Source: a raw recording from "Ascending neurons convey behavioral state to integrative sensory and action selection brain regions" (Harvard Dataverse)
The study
The authors screened Drosophila driver lines labelling ascending neurons, which project from the ventral nerve cord to the brain. They recorded axon calcium in tethered adult females behaving on an air-supported-type spherical treadmill, spontaneously or after CO2 puffs, to learn what these neurons encode and where they project.

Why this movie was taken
It is one of 50 lines shown. Different lines label different neurons and are not controls for each other. SS42008 split-Gal4 drives OpGCaMP6f (cyan, calcium) and tdTomato (red, activity-independent). Top: side camera, fly facing right, scale unknown. Bottom: simultaneous two-photon cross-section of the neck connective, about 0.25 µm/pixel horizontally. White outlines and magenta numbers 0–3 are burned-in axon ROI marks. The clip lasts 9.97 s at 30 frames/s (seconds 60–70 of a 150 s composite); the two-photon image updates only about 4.3 times/s. No puff occurs; one ended about 7.7 s before the start. The panel is noisy, compressed and not dF/F, so small calcium changes may be invisible; black margins are probably padding or motion correction.

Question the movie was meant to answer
Does fluorescence in the marked axons change with what the fly is doing, and if so, with which behavior?

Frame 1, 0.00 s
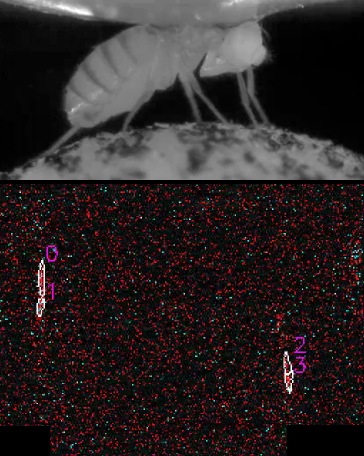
The ascending neurons in this fly carry news of the body to the brain: their cell bodies and dendrites lie in the ventral nerve cord, where leg motor circuits and limb sensory afferents converge, and their axons climb through the neck connective. The two-photon plane cuts across those axons, with ROIs 0 and 1 on one side of the connective and 2 and 3 on the other, probably a bilateral set of matching neurons. When such an axon fires, calcium enters through voltage-gated channels and OpGCaMP6f brightens, then fades over a few hundred milliseconds or more as calcium is cleared; tdTomato marks the axon regardless of activity. The experiment asks which action, such as walking, grooming or resting, accompanies that calcium rise.

Right now the fly is in a standing posture, with the visible forelegs and middle legs reaching down to the ball and a hind leg stretched back behind the abdomen. No leg is lifted to the head or abdomen to groom, although one frame cannot separate standing from a moment within a step. The outlined axons contain some tdTomato but no OpGCaMP6f signal that stands clear of the noise, so strong activity is not evident; weak or tonic firing could still be hidden.

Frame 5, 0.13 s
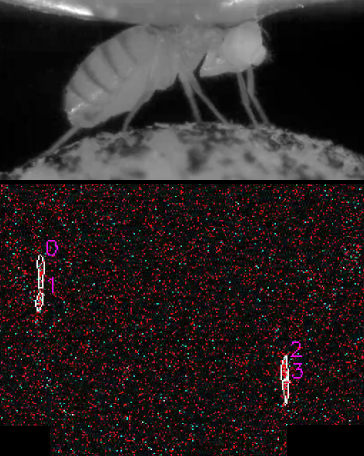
The fly is holding its stance: every visible leg keeps the same ground contact across 0.13 s, and the ball does not visibly turn. A walking fly typically completes a step in roughly a tenth of a second, so this stillness favours quiet standing over a moment caught within a stride. Posture is probably held by sustained motor-neuron drive, adjusted by feedback from leg proprioceptors.

The ascending axons show no clear calcium response in the one new two-photon image. OpGCaMP6f inside all four ROIs stays within the noise, while tdTomato remains detectable, most plainly in ROIs 2 and 3, so the axons are still in the imaging plane. The outlined axons shift slightly and change shape, most likely because the connective moved or was re-registered, since tdTomato does not report firing. Standing therefore coincides with no strong axonal activity so far, a useful baseline if the fly starts to move.

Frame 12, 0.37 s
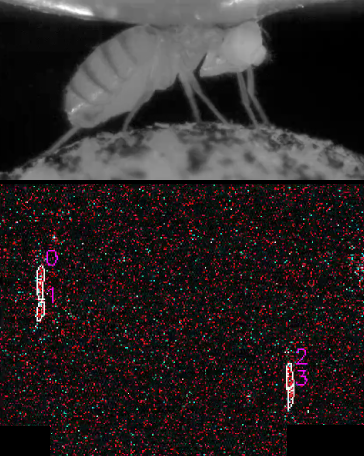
The fly keeps standing, and its ascending axons still give no clear sign of a calcium response. All visible feet stay planted and the ball does not turn, so the stance has now lasted more than a third of a second, longer than a typical walking step. This strengthens the reading of rest rather than a pause within a stride.

The connective itself has probably shifted. In the single new two-photon image, both axon groups are displaced in roughly the same direction, and a faint unlabelled patch at the edge of the tissue appears to move with them. Since the legs are still, the cause may be internal, such as neck-muscle tension or hemolymph movement, though image registration could contribute. Gut movement is less likely if the thoracic gut was removed, as in a published dissection for imaging the thoracic neck connective (PMC6197219).

tdTomato still fills the outlined axons, while the few OpGCaMP6f specks in and around them do not exceed the noise. Quiet stance therefore remains a baseline without strong detectable activity, and weak tonic firing is not excluded.

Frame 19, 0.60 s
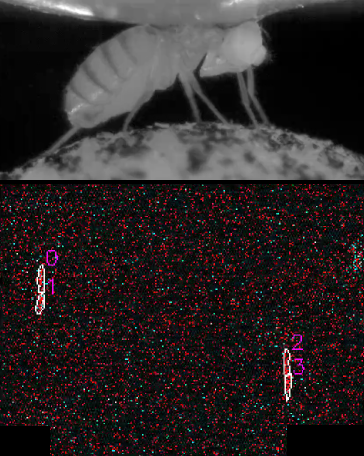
The fly is still at rest, and its ascending axons show no calcium rise that separates from the noise. Every visible foot keeps its place and the ball stays still, so the stance now spans 0.6 s. With no step, limb proprioceptors are probably reporting a nearly constant posture, giving movement-encoding neurons little new to signal; which neurons this line labels in that respect is not yet testable.

The single new two-photon image shows the axons of ROIs 2 and 3 displaced along the section's long axis, whereas the 0/1 pair mainly shortens at one end. This uneven change suggests slight deformation or tilt of the connective rather than a purely rigid shift, although noisy outlines and registration could also produce it. tdTomato persists in both pairs, so they have not left the plane.

The edge patch I called unlabelled is in fact visible in the OpGCaMP6f channel; it could be autofluorescence or an unmarked labelled structure, and it shows no clear brightening.

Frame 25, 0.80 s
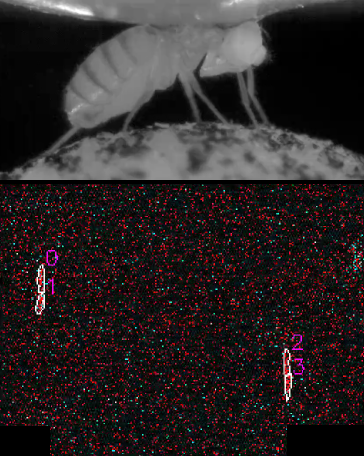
The fly continues to rest: every visible foot stays planted, the ball does not turn, and neither the abdomen nor the head visibly moves, so quiet stance now spans 0.8 s, the time of several walking steps. Holding still is not neural silence. In flies and other insects, slow motor neurons can fire tonically to keep leg muscles tensed, and position-sensitive proprioceptors can keep signalling a fixed joint angle; both are probably at work here, though neither is measured.

The ascending axons cannot be judged anew, because the two-photon panel still shows the image already present at 0.60 s. The unchanged OpGCaMP6f and tdTomato signals are therefore not evidence of steady calcium or of a stationary connective over these 0.2 s. A small, brief response could have begun unseen, but with posture constant there is no visible action for it to accompany.

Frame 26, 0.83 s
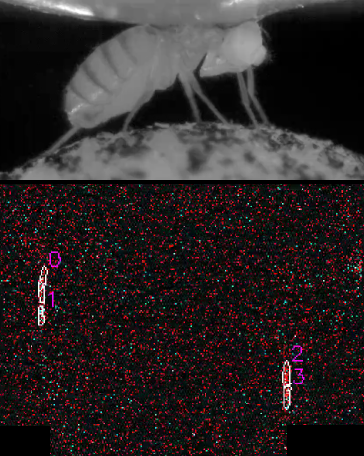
The fly is still standing quietly, with every visible foot and the ball unmoved, and the one new two-photon image again shows no calcium response in its ascending axons that stands clear of the noise. A few OpGCaMP6f specks sit in ROI 1, but similar specks are scattered through the surrounding tissue and were already present there before, so a single image does not make them a firing event.

What changes is probably the connective's position. The axons in ROIs 2 and 3 shift along the long direction of their profile, while the 0/1 pair extends at its lower end and stays nearly fixed at the other. Since the pair shortened earlier, this looks like slight, changeable deformation or tilt, perhaps from neck muscles or hemolymph movement, although outline fitting to noisy tdTomato could produce the same effect. The fainter OpGCaMP6f-channel patch at the tissue edge may likewise reflect displacement, so it is not evidence of falling activity.

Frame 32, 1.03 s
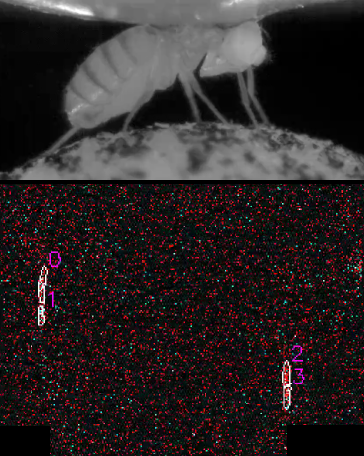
The fly stays in quiet stance, now for just over a second: all visible feet keep their footholds, the ball does not turn, and the head and abdomen hold their positions. Such steadiness suggests that its walking and grooming circuits are not driving the legs at present, while postural motor output probably continues. The last CO2 puff ended almost nine seconds ago, so this rest is not an immediate reaction to it, although a lingering effect cannot be excluded.

The ascending axons provide no new evidence, because the two-photon panel still holds the image from 0.83 s; their unchanged OpGCaMP6f and tdTomato signals do not show that calcium stayed constant. Since OpGCaMP6f fluorescence usually outlasts a burst of firing by a few hundred milliseconds, a strong response begun during this gap would probably still be detectable in the next image.

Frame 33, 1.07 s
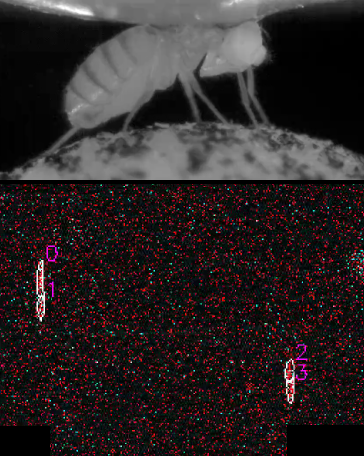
The fly is still standing quietly, with feet, ball, head and abdomen unmoved, and its ascending axons show no calcium rise that separates from the noise. This new two-photon image closes the gap since 0.83 s. No lingering OpGCaMP6f signal fills any ROI, so a strong burst during that time is unlikely, though weak or tonic firing could still be hidden. The few OpGCaMP6f specks in ROI 1 are gone, supporting the earlier reading that they were noise.

tdTomato remains in both axon pairs, which have moved slightly apart: 0/1 outward and upward, 2/3 outward and shorter at its lower end. A rigid shift alone would not separate them, so the connective probably deforms or tilts a little, perhaps through neck-muscle tension or hemolymph movement, although registration and outline fitting could contribute. The OpGCaMP6f-channel patch at the tissue edge is clearer again without any visible action, which fits displacement better than a behavior-linked response.

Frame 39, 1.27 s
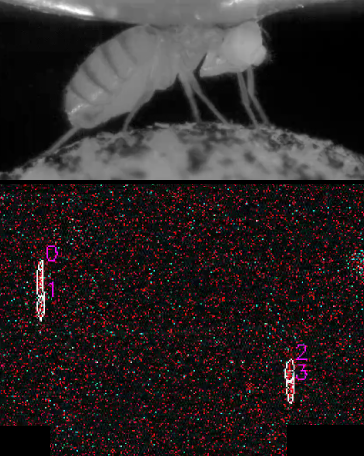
The fly remains in quiet stance, now for nearly 1.3 s: no foot is lifted or replanted, the ball does not turn, and the head and abdomen stay where they were. Its leg circuits have produced no visible corrective step, so the standing posture appears mechanically stable, with any ongoing postural adjustments too small to see here.

The ascending axons cannot be assessed over this interval, because the two-photon panel still holds the image from 1.07 s, and the matching OpGCaMP6f and tdTomato patterns are one measurement shown twice. The evidence linking rest to a lack of strong axonal activity is therefore no stronger than before, and the next new image is needed to show whether calcium changed in this gap.

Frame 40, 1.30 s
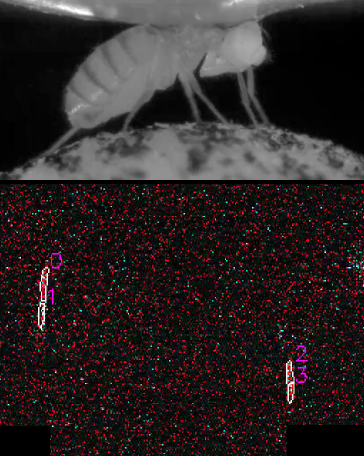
The fly is still resting on unmoved feet, and its ascending axons again show no calcium rise that separates from the noise. This new two-photon image closes the gap since 1.07 s: OpGCaMP6f does not fill any ROI, so a strong burst with the usual slow decay is unlikely. A few OpGCaMP6f specks lie in the upper part of ROI 0, but similar ones are scattered through the surrounding tissue, so only persistence in later images would suggest activity.

The 0/1 pair shifts downward and inward and tilts, reversing its outward, upward displacement at 1.07 s, while the 2/3 pair stays almost in place. One side of the connective therefore seems to move back and forth more than the other, probably through local deformation by neck-muscle tension or hemolymph movement, though registration could contribute. tdTomato remains in both pairs. The OpGCaMP6f-channel patch beyond the 2/3 pair stays visible while that side hardly moves, which is compatible with earlier changes being displacement.

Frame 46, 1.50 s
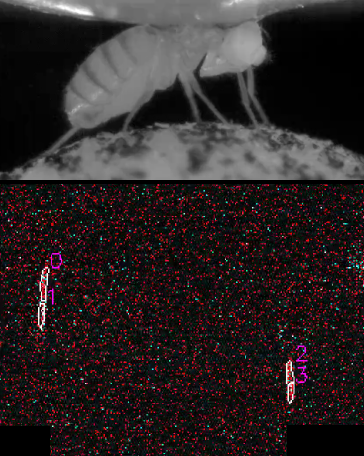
The fly goes on standing quietly, now for 1.5 s: every visible foot keeps its foothold, the ball does not turn, and no leg, head or abdominal movement begins. Any walking or grooming command is therefore still absent or too weak to move the limbs, while postural motor output probably continues.

The ascending axons give no new reading, because the two-photon panel still holds the image from 1.30 s. The OpGCaMP6f specks in ROI 0 are the same measurement shown again, so their presence does not count as the persistence that would suggest firing. The unchanged position of both axon pairs likewise does not show that the connective has stopped shifting.

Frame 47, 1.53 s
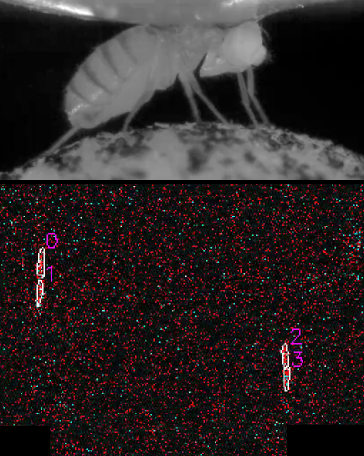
The fly keeps standing with feet, ball, head and abdomen unmoved, and its ascending axons still show no calcium rise that separates from the noise. This new two-photon image covers the gap since 1.30 s. The OpGCaMP6f specks in ROI 0 have not persisted, so they were probably noise, and the few now in ROI 3 are no stronger than those in the surrounding tissue.

The connective makes its clearest shared movement so far: both axon pairs, still carrying tdTomato, move up the section and slightly sideways together. The OpGCaMP6f-channel patch at the tissue edge appears to rise with them, which supports real displacement over outline-fitting error. The 1.30 s impression that one side moves more is therefore not a consistent pattern. With the legs still, neck-muscle tension or hemolymph movement is a plausible cause, though whole-image registration could also produce a common shift.

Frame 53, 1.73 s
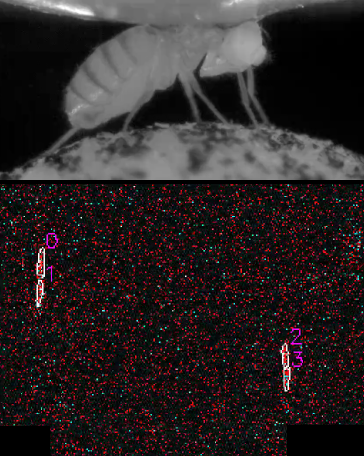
The fly continues its quiet stance, now for just over 1.7 s: all visible feet keep their footholds, the ball does not turn, and the abdomen and head stay still. The two hind legs rest at different angles, one stretched back behind the abdomen and one nearly vertical beneath it, so proprioceptors in the two legs are probably reporting different but constant joint angles. Any of these ascending neurons that encode posture rather than movement could therefore be tonically active, which a raw, noisy image might not reveal without a change in posture for comparison.

The ascending axons cannot be reassessed over this interval, because the two-photon panel still holds the image from 1.53 s. The OpGCaMP6f specks in ROI 3 are that same measurement, so they do not show lasting calcium, and whether the connective's shared shift has reversed remains unknown.

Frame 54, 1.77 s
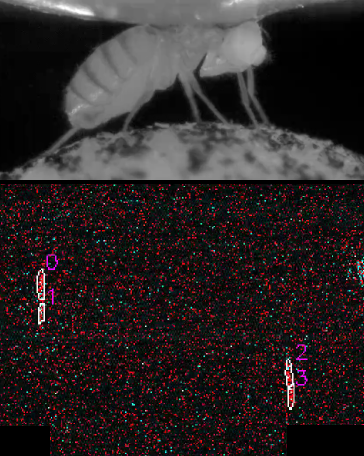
The connective has reversed its shared shift while the fly stands still, with feet, ball, head and abdomen unmoved. In this new two-photon image, both axon pairs drop back down the section, and the 2/3 pair also moves slightly outward. The patch at the tissue edge drops too, so the tissue or the whole image is moving back and forth, rather than individual outlines wandering. With no limb movement to drive it, neck-muscle tension or hemolymph movement remains plausible, but registration could also do this.

The ascending axons show no calcium rise that separates from the noise. The OpGCaMP6f specks in ROI 3 are gone, so they were probably noise, and the few at the top of ROI 2 have the same weight until they persist. tdTomato still fills both pairs. The edge patch looks denser in the OpGCaMP6f channel, but a slight movement along the neck, through the section plane, could cause this, and no action accompanies it.

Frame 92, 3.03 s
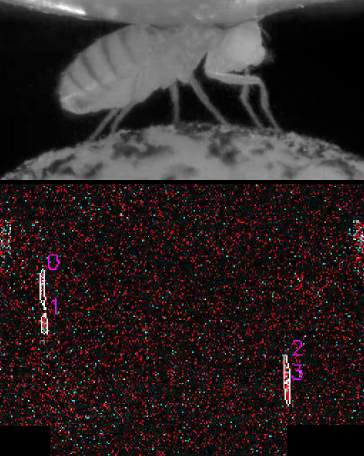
The fly ends its rest with a bout of stepping whose direction soon reverses. Its feet stay planted until 2.33 s; within the next 0.1 s the trailing hind leg swings forward, then a foreleg reaches ahead, and the ball turns backward beneath the body, as in forward walking. From 2.60 to 2.93 s the ball instead rolls toward the head, more than undoing that progress, while the forelegs reach and press ahead of the body and the abdomen is held higher. On such treadmills this direction corresponds to brief backward walking (PMC6197219), although braking or recoil of the ball could contribute. Backward turning resumes by 3.0 s. Descending commands probably engaged the leg motor circuits, but without steady forward drive.

This is the first test of movement, and the ascending axons do not yet show an OpGCaMP6f rise that stands clear of their resting level. A response may be building, because the indicator lags firing and stepping disturbs the measurement: near 2.83 s the 2/3 outline jumps across the section while 0/1 scarcely moves, then returns, so values there are unreliable. A spot holding both tdTomato and OpGCaMP6f appears below 2/3 at 2.47 s and is gone by 2.70 s; it is probably a labelled neurite outside the ROIs that tissue motion carried into the section. OpGCaMP6f-channel patches at both tissue edges also lie outside the ROIs; displacement probably contributes, though activity cannot be excluded.

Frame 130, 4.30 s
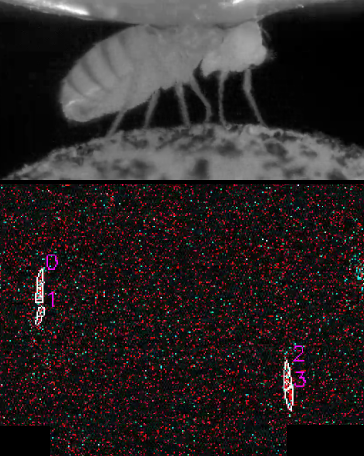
The fly keeps walking, mostly forward but in surges. The ball turns backward beneath the body until 3.60 s, rolls toward the head from 3.63 to 3.87 s while the forelegs draw together beneath the head, then turns backward faster than before until the end. One foreleg swings out clear of the ball at 3.23 s and lands, another swing follows near 3.47 s, and at 3.97 s a foreleg is held horizontally ahead. Descending drive probably sustains the leg pattern generators, while load and joint feedback help time lift-off and touchdown.

The ascending axon in ROI 0 now carries more calcium than at rest. Its OpGCaMP6f averages about 1.7 times the resting brightness in the images from 3.17 to 4.10 s, whereas its tdTomato is no brighter, so movement into focus is not a sufficient explanation. ROI 2, its likely counterpart on the other side, brightens in some images, and ROIs 1 and 3 stay near their resting levels. The rise follows the onset of stepping and outlasts single swings and the brief reversal, which suggests a signal about walking or leg movement in general, although the slow indicator cannot resolve steps.

Both pairs drop together near 3.67 s, then rise again, probably with tissue motion or re-registration, and the spot below 2/3 reappears in that image. The latest two-photon image is carried over from 4.10 s, leaving the final 0.2 s unmeasured.

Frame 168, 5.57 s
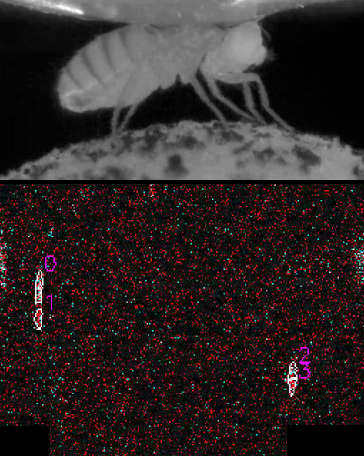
The fly shifts from largely forward stepping to a back-and-forth sequence of foreleg movements and repositioning. Forelegs reach ahead, clear of the ball, at 4.50, 4.77 and 5.14 s. The ball rolls toward the head at 4.47–4.67, 4.80–5.00 and 5.20–5.34 s, with backward turns between, so it makes little net progress before turning backward again by 5.57 s, when the forelegs and middle legs reach ahead and the hind legs stand under a raised abdomen. Leg motor circuits are therefore active without sustained propulsion, perhaps during searching, bracing or brief backward steps. The forelegs draw close beneath the head around 4.93 and 5.37 s, but this side view does not establish rubbing.

The axon in ROI 0 stays brighter in OpGCaMP6f, averaging about 1.8 times its resting level from 4.33 to 5.50 s, while its tdTomato does not increase. ROI 2 is modestly brighter and ROIs 1 and 3 show no consistent rise. Calcium stays raised for longer than a second of poor net progress, so these neurons more probably follow leg movement or walking effort than distance travelled forward.

Both tdTomato-containing pairs rise near 4.93 s, then drop, suggesting shared tissue motion. The spot below 2/3 returns at 4.33 s and is gone by 4.57 s. OpGCaMP6f-channel patches are visible at both tissue edges, especially at 5.14 and 5.57 s; a sideways shift alone would not easily reveal both, so deformation, motion through the plane or activity outside the ROIs remains possible.

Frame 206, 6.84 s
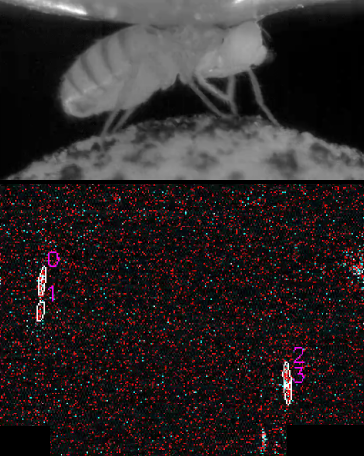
The fly returns to forward walking, so the uneven phase at 5.57 s did not end in rest. The ball carries its markings mainly backward through 6.20 s while the legs are repeatedly repositioned, then turns backward in a fast burst from 6.44 to 6.57 s. From 6.60 to 6.84 s it rolls toward the head, so the bout ends in another reversal. A foreleg reaches ahead, clear of the ball, at 6.00, 6.40 and 6.64 s, and a hind leg is far back at 6.64 s before both gather beneath the abdomen. Descending drive has probably re-engaged the stepping circuits, with leg feedback timing each swing.

The axon in ROI 0 remains bright in OpGCaMP6f through most of this bout, again well above its resting level without brighter tdTomato, and is brightest at 6.20 s, when a cluster of OpGCaMP6f pixels fills much of the visible profile. ROI 2 is modestly raised and ROIs 1 and 3 show no consistent rise. Sustained activity during walking is therefore likely in at least this axon. Individual values are uncertain here: at 5.77 s the 2/3 outline drops to the image border while 0/1 hardly moves, then 0/1 shortens, and the 6.40 s image repeats that of 6.20 s.

The edge patch beside 0/1 dominates at 5.77 s, and the one beyond 2/3 at 6.00 s, as the axons shift sideways, so displacement explains at least part of their appearance. The spot below 2/3, holding tdTomato as well as OpGCaMP6f, comes back from 6.67 s.

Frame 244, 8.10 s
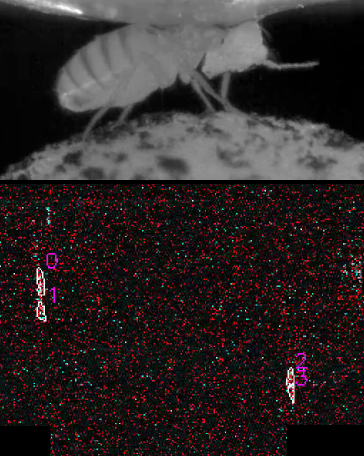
The fly lapses again into uneven stepping, with leg circuits active but propulsion intermittent. From 6.84 to 7.47 s the ball only rocks, although a foreleg is placed farther ahead by 7.27 s. It turns backward a little to 7.54 s, rolls toward the head to 7.77 s, and is almost still until 7.90 s. It then rolls toward the head again as a foreleg reaches horizontally ahead, clear of the ball, at 8.10 s, so the fly is braking or stepping backward rather than resuming forward walking. Descending drive probably fluctuates here, though the reach could be an exaggerated step or searching for footing.

The axon in ROI 0 loses most of its raised OpGCaMP6f: still bright at 6.90 s, it has dropped close to its resting level by 7.37 s and stays low through 8.07 s, while tdTomato remains. The fall follows the slowing of leg and ball movement by a few tenths of a second, as expected when firing declines and calcium is cleared. It strengthens the link with walking vigour, although only four images sample the lapse. ROI 2 also falls slightly.

Both pairs drop and shorten together at 7.47 s, then recover, probably with tissue motion. The spot below 2/3 persists at 7.04 s, then vanishes by 7.27 s while 2/3 barely moves; it contains tdTomato too, so local deformation or motion through the plane is a likely cause, with changing activity possible in addition. Other spots appear briefly above 2/3 and, at 8.10 s, above 0, without a consistent link to any action.

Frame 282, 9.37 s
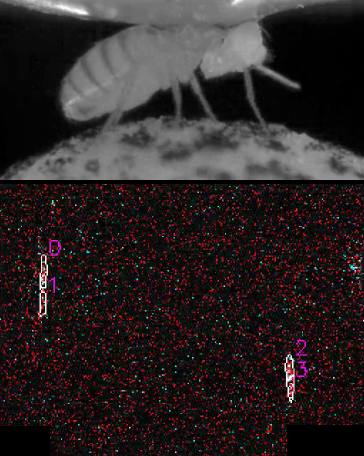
The fly regains forward walking, but only after a further reversal. The ball rolls toward the head until about 8.37 s, turns strongly backward to 8.60 s, rocks toward the head once more near 8.70 s, and from 8.77 s turns backward without interruption to 9.37 s, while the forelegs alternate between reaching ahead and gathering beneath the head. A hind leg trails far back at 9.17 s and has swung forward by 9.37 s, as expected when descending drive sustains the stepping circuits and leg feedback times the swings.

The axon in ROI 0 brightens again in OpGCaMP6f as stepping recovers, averaging about 1.5 times its first resting level from 8.30 to 9.24 s, again without brighter tdTomato. The increase is smaller and more variable than in the earlier bout, but its return after the lapse makes a walking-related signal more convincing. ROI 2 is modestly raised, and ROIs 1 and 3 show no consistent change. The 8.74 s image repeats that of 8.54 s.

The spot below 2/3 returns at 8.30 and 8.94 s, and faintly at 9.17 s, with 2/3 almost in place. It holds tdTomato as well as OpGCaMP6f, which favours a labelled structure entering the plane by tilt or motion along the neck; no single leg posture accompanies it. The patch beyond 2/3 persists throughout, so it does not follow individual steps.

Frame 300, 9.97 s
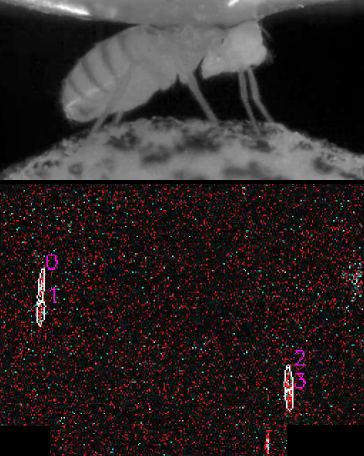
The fly stops walking, so the steady bout described at 9.37 s was already near its end. By 9.47 s the extended foreleg has landed beside its partner; the middle legs make a last small adjustment by 9.57 s, and then feet and ball stay still to 9.97 s. Descending drive to the stepping circuits has probably fallen, or an active halting command has intervened, leaving postural motor output.

The axon in ROI 0 keeps more OpGCaMP6f than in the opening rest across three new images, though values vary between them and tdTomato is no brighter. Less than half a second has passed since the halt, so calcium and indicator left over from walking could explain this; tonic firing in the new posture cannot be excluded. Halting itself produces no distinct extra rise. Taken with the earlier bouts, OpGCaMP6f in this axon is raised during walking compared with the opening rest, whereas ROIs 1 and 3 show no consistent change.

The spot below 2/3 is present in all three images and contains tdTomato as well as OpGCaMP6f. It is therefore probably a labelled neurite outside the ROIs, moving in and out of the plane; activity could add to its signal, but walking is not required for it to appear.

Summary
Ascending neurons carry information about body state from the ventral nerve cord to the brain. In this fly, OpGCaMP6f should brighten when their axons fire, while tdTomato marks them regardless of activity.

The fly stood still until 2.33 s, probably held by postural motor output, then stepped until about 9.5 s and stood again to 9.97 s. Net movement was forward, but not steady: the ball repeatedly rolled toward the head, for example at 2.60–2.93, 3.63–3.87, 4.47–4.67, 6.60–6.84 and 7.94–8.37 s, as in brief backward steps or braking. Stepping made little net progress from 4.73 to 5.37 s, and ball movement weakened from 6.84 to 7.9 s. Forward walking was most continuous from 8.77 s until the halt. Descending drive to the stepping circuits probably rose and fell with these changes.

OpGCaMP6f in ROI 0 rose after stepping began, was clear by 3.17 s, stayed high through the first long bout, fell almost to rest during the lapse at 7.37–8.07 s, and rose again as walking recovered. Its tdTomato did not rise. ROI 2 changed in the same direction but less; ROIs 1 and 3 showed no consistent change. The axons also shifted, even during rest.

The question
Yes, in part: fluorescence in at least one marked axon changed with behavior, and the behavior was walking. ROI 0 averaged about 1.6 times its opening-rest brightness in OpGCaMP6f during stepping (40 to 65 on the 0–255 display scale), with tdTomato (152 to 141) and nearby background (16 to 14) not increased. ROI 2 rose from 37 to 54, with lower confidence; ROIs 1 and 3 did not change detectably. ROIs 0 and 2 are each the upper profile of their pair and may be bilateral counterparts. The signal stayed high through ball reversals and poor net progress, so leg movement or walking effort fits better than forward distance, but the slow indicator cannot separate forward from backward steps or foreleg reaching. The evidence is one rest-to-walk transition and one lapse, in a compressed raw image whose outlines hide much of each axon; some images repeat, and motion spoils others (2.83, 5.77 s). Puff responses and unambiguous grooming were not sampled. ROI-averaged, motion-corrected dF/F over many bouts is needed to assign an encoding.

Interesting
1. A spot below ROIs 2/3 came and went from 2.47 s, absent in the opening rest but present in the closing one, and held both tdTomato and OpGCaMP6f. It is probably a labelled neurite outside the ROIs (moderate confidence). A z-stack would trace it; comparing its OpGCaMP6f with its tdTomato would separate firing from movement into the plane.

2. The axons shifted together at 1.53 s and reversed at 1.77 s while the legs were still. Neck-muscle tension or hemolymph movement might move the connective (low confidence, since registration could do this). Unregistered images, with simultaneous filming of the neck and proboscis, would test it.

3. ROI 0 stayed brighter in the closing rest than in the opening one. Calcium left over from walking is the simplest explanation, but posture also differed: one hind leg stretched behind the abdomen at 0.00 s, and both stood beneath a raised abdomen at 9.97 s. A longer rest would show whether the signal decays, and comparing dF/F across many rests sorted by joint angles would reveal tonic posture coding.

